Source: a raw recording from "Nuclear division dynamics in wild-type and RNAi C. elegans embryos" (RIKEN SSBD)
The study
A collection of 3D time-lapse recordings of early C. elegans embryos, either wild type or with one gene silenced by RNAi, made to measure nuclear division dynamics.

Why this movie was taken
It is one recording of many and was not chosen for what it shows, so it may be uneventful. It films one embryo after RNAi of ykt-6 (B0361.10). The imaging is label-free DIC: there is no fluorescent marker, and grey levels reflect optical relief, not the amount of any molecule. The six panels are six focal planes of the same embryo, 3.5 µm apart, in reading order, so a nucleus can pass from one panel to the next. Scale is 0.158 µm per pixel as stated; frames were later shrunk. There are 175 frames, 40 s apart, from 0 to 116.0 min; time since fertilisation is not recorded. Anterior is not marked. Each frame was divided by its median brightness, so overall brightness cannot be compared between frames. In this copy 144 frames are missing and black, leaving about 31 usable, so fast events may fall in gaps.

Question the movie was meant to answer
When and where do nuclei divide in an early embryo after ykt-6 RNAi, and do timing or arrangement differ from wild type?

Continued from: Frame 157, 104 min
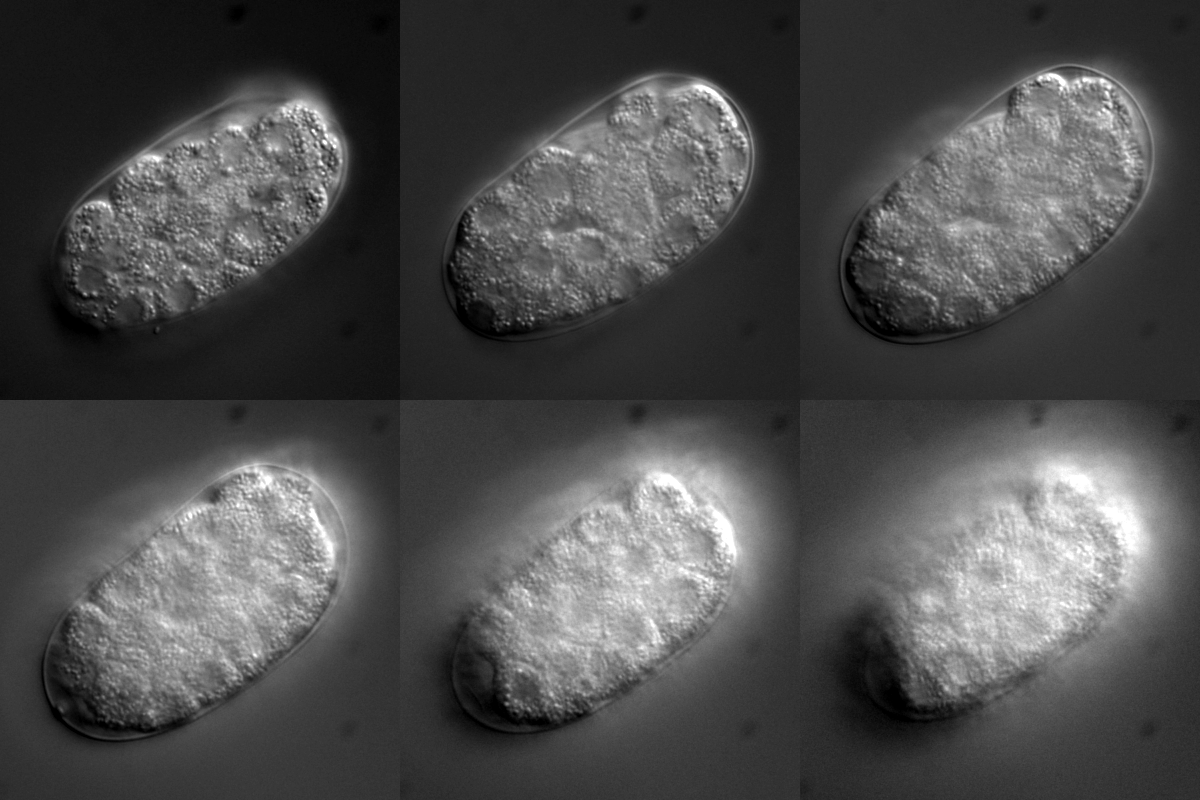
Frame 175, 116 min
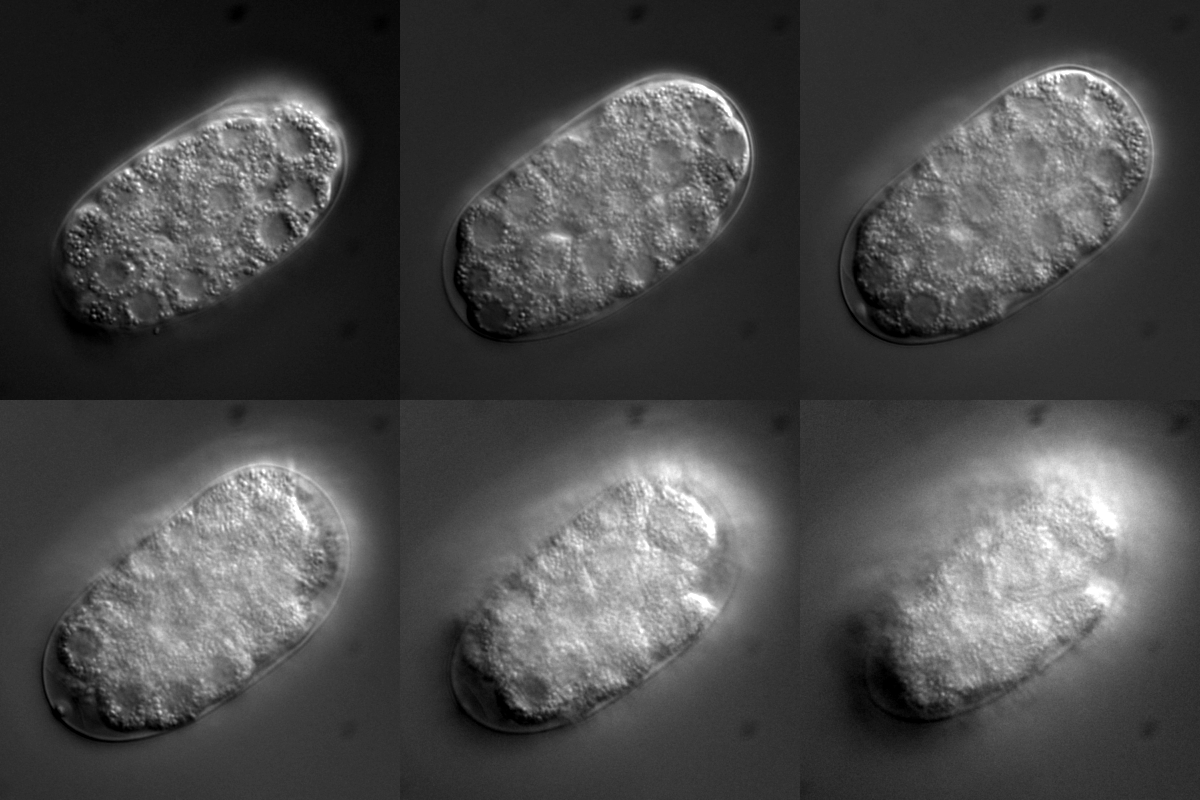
The embryo is in interphase across most cells, and its nuclei have grown. The small, soft clear areas of 104 min are now larger and sharply round in the shallow planes and at the anterior end, where two neighbouring cells show crisp nuclei. Nuclear import after envelope re-formation would explain this. About 23 min after the last AB round began, no new synchronous round is evident, compatible with wild-type cycle lengthening.

The ventral indentation has closed into a nearly smooth flank, probably as neighbouring cells spread over the candidate E daughters that had sunk inward there. Distinct nuclei have returned in the middle planes where the candidate E region was granular, so division followed by nuclear re-formation is plausible, but their lineage is unproved. In deeper planes, a new cleft separates posterior cells, probably through rounding or rearrangement.

By the end of the recording, *ykt-6* RNAi shows no clear timing or arrangement defect, although gaps and unknown knockdown efficiency could hide a mild one.

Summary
The zygote polarises through actomyosin flow and PAR proteins, and then divides into daughters that differ in size, fate and cycle length (known from other work). Here the zygote had a deep pseudocleavage furrow and two separate pronuclei at 0 min. By 1 min the pronuclei had met and the furrow had relaxed; at 5 min a spindle lay on the long axis. By 11 min it had divided unequally into a larger AB and a smaller P1. AB had divided by 23 min and P1 by 27 min, leaving a small P2 at the posterior end. The AB descendants probably divided again at about 34–39, 49–52, 67–69 and 91–93 min. In each round they lost crisp nuclei and rounded up; they later re-formed nuclei and flattened against their neighbours. EMS and P2 probably divided between 41 and 49 min, and MS, perhaps with E, between 55 and 61 min. Two ventral cells, probably the E daughters, kept crisp nuclei through the AB round at 93 min and sank inward between about 77 and 97 min. By 116 min the embryo held many small cells, mostly in interphase.

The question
The movie answers partly. AB divided before P1 (23 and 27 min), P1 divided unequally along the long axis, and later AB rounds were spaced roughly 14, 17 and 24 min apart, within a few minutes given the gaps. One wild-type recording from the same dataset divided AB at about 19 min and its AB descendants at about 36, 49, 65 and 90 min, a very similar series. AB divisions covered the anterior and dorsal regions, while slower cells lay ventrally and posteriorly. I see no clear departure from wild-type order or layout, and nucleated cells with closed borders at 27, 55, 77 and 116 min argue against widespread cytokinesis failure. Gaps hide most anaphases, later lineages were inferred from position, and temperature and knockdown efficiency are unknown. A mild timing defect cannot be excluded, nor can YKT-6 be called dispensable.

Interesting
1. Nuclei shrink as cells divide: the ABa and ABp nuclei were about 7–8 µm across at 27 min, against roughly 4–5 µm for most measurable nuclei at 116 min. Cell volume or a limited supply of imported proteins and membrane could set their size. I am confident of the decrease, less of the exact sizes, and not of its cause. Measuring nuclear and cell volumes with a nuclear-envelope marker, with and without *ykt-6*, would test it.

2. Two neighbouring ventral cells appear to ingress. Their nuclei moved from about 6 and 8 µm beneath the eggshell at 77 min to about 13 µm at 97 min, still crisp, while other cells came to lie over them; by 104 min they had lost those nuclei. This fits Ea and Ep, which internalise from the 26-cell stage (PMC3583717) and have a long cycle of 40–42 min (PMC4152275). I am confident of the inward movement, moderately of the identity. An *end-1* or *end-3* reporter with membrane and myosin markers would test both, and whether *ykt-6* loss slows the movement.

3. The cell mass left the anterior eggshell at 34–39 min, then the posterior one by 49 min, remaining away at 55 min. Division-linked tension within a confining shell probably repacked it. I am sure of the shift, less of its cause. Tracking membranes and myosin, or altering shell confinement, would test it.

